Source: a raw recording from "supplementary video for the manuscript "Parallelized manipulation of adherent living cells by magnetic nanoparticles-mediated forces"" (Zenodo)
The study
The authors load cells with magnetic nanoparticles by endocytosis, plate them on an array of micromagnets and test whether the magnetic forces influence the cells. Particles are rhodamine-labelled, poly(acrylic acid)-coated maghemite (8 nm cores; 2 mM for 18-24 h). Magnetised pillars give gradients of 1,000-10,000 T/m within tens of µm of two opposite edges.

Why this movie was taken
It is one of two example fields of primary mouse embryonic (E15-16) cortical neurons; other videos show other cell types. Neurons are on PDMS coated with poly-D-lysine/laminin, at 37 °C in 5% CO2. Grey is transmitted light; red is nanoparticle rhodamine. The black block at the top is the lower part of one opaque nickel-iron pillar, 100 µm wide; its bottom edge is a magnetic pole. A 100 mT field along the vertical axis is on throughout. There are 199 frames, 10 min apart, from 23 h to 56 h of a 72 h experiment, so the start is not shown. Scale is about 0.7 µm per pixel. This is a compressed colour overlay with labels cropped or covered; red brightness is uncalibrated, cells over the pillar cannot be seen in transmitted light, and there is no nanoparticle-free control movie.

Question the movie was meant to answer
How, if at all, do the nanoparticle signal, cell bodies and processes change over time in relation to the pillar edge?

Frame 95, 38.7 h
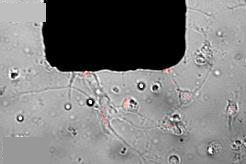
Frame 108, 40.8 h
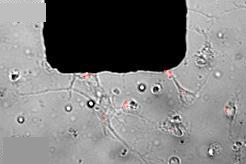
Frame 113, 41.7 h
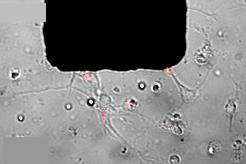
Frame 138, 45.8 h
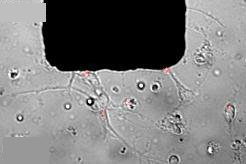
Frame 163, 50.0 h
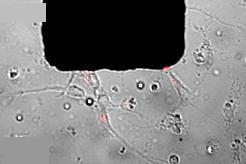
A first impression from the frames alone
A straight thread to the pole appears in the step when a neuron rounds up, and may outlive the cell's activity by many hours. Seen: at 36.8 h the central soma is compact and a thread spans about 17 µm to the pole. Faint rhodamine is at its pole end at 37.0 and 37.3 h. The thread remains after the signal there is gone, and a very faint line at the same place still seems present in close-ups near 50-55 h. The bulk of the load stays on the neighbour-facing side. Inference: a small loaded packet may have pulled a tether when the cortex weakened. A bare membrane tube attached to a dying cell would be expected to retract or bead, so persistence suggests substrate adhesion, a cytoskeletal core, or a retraction fibre left where the cell already had an unseen attachment.

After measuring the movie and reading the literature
Collapsing neuron gains a lasting thread to magnet
In one nanoparticle-loaded neuron, 10-20 minutes after the cell body began to shrink and round up, a hair-thin straight thread appeared across 16 micrometres of bare surface to the magnet edge and stayed there for the remaining 19 hours; what the thread is made of was not tested.

What cannot be tested comes first: there is no membrane, actin or death marker, no field-off period and no particle-free movie. This is one thread from one neuron.

A loaded neuron sits roughly 17 um below a magnetic pole. For almost 14 h no line is detectable in the gap. At 36.5 h the soma begins to contract and at 36.67 h it is compact and dark. At 36.83 h, one frame later, a straight line about 16 um long crosses the gap. Contrast along it exceeds the maximum of the first 83 frames in 116 of 116 later frames. It is visible in single unprocessed frames and follows stage drift (r=0.97), so neither averaging, registration nor compression made it. The movie is a compressed excerpt starting at 23 h, so earlier history is unknown.

The late persistence that the first reader doubted is firm. The line keeps its place to 56 h, after losing about half its contrast in the first hours, and it continues close to the soma, though a true join is unresolved. Weak red is at the pole end in frames 84-87 and 98. It is not explained by bright frames, but it bleeds sideways, and similar red occurs in one null box near other structures.

The best reading is a membrane tube drawn by a small packet and then stuck down. A second neuron in this movie sends a red bolus to the pole at 35.0 h, transiently, and at 38.3 h, lastingly, with a thread that thickens. The authors describe that cell, with matching times, as their single clear event among 22 positions; the passages read do not mention the central thread. That comparison also cuts the other way: the second neuron did not collapse, so collapse is not needed for a tube. One collapsing cell away from the pole showed no obvious thread (0 of 1). S8 showed no lasting thread (0 of 1 movie); its two loaded round cells moved whole.

The main rival is a fibre left at cell death, as in apoptotic footprints. A faint earlier filament, up to about a tenth to a quarter of the later contrast, is not excluded. A field-aligned trail of particles or debris also remains possible, since the line lies within 3 degrees of the field axis.

The claim kept is narrow: in this cell a static thread to the pole appeared 10-20 min after rounding began and lasted at least 19 h. It is a second, apparently unreported instance of a known kind of magnetic tube, or a death remnant; labels, faster frames and counts at pole versus non-pole sides would decide.

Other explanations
1. Retraction fibre or apoptotic footprint from a pre-existing fine process, about 22%. For: dying cells leave substrate-bound actin-rich fibres (PMC12528690); a faint earlier line up to about a tenth to a quarter of later contrast is not excluded; the line is fixed. Against: no process or lamella seen there beforehand.
2. Chain or trail of particles or debris shed by the cell and aligned by the field, about 15%. For: field-parallel within 3 degrees, dark spots, appears at collapse. Against: no red detected along it; early line nearly continuous.
3. Active outgrowth or apoptotic protrusion, about 5%. Against: no later thickening or growth; beaded apoptopodia not found in the neuronal cells tested in PMC4490561.
4. Process of an unseen cell on the pillar, about 2%. Against: coincidence with rounding.
5. Imaging or compression artefact, under 1%: moves with the sample, 116 of 116 frames.

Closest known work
Nearest: PMC7555211 (opened; source). Same movie, same kind of magnetically drawn tube, from a viable neighbour. Differs: that tube carries load, thickens and stretches the soma; this one is thin, static, without lasting visible load, from a collapsed cell. What is left as new: one tube-like thread appearing just after collapse and lasting at least 19 h.
PMC12528690 (opened): apoptotic retraction leaves substrate-bound F-actin-rich membrane that rounds into vesicles; same as a fixed remnant of a dying cell; differs in cell types, no magnetic pull, and laid where the cell had been.
PMC4490561 (opened): beaded protrusions of apoptotic monocytes; they fragment and were not found in neuronal cells tested.
PMC5962660 (passages opened): review of force-mediating nanoparticles in neurons, including filopodium and growth-cone stretching.
PMC10165398, PMC8832490 (abstracts only): rounding with retraction fibres; nanotubes pulled by motors. PMC4691347 was not in the open collection, not read.
Searches 14-16, 20-23, 28, 32, 35 found no magnetically drawn tube outlasting a collapsed neuron; this is limited to the open collection.

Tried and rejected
Sensor or codec line: rejected. Repeated frames: none. Averaging as the source: rejected, since the line is seen in single unregistered frames and in 116 of 116 single-frame measurements. Bright red frames as the cause of the tip signal: rejected, 0 of the 40 reddest frames. Bulk transfer of load: not seen, soma red about 4,250-4,750 in frames 82-87. Measurements that failed or went against the reading: the template subtracts early frames and so cannot by itself exclude a static earlier line; shifted-template nulls at dx 24-30 overlapped other structures; the column scan also rises at x=104-106 beside the left cells; the tilted-line search ranks the right cell's process (14.3) above this thread (10.9) and dates this step at 82-83 because of its median window; the S8 line search was confounded by moving cells; thread centroid scatter (0.25-0.41 px) exceeds that of a bead (0.04), so small wobble is not excluded.

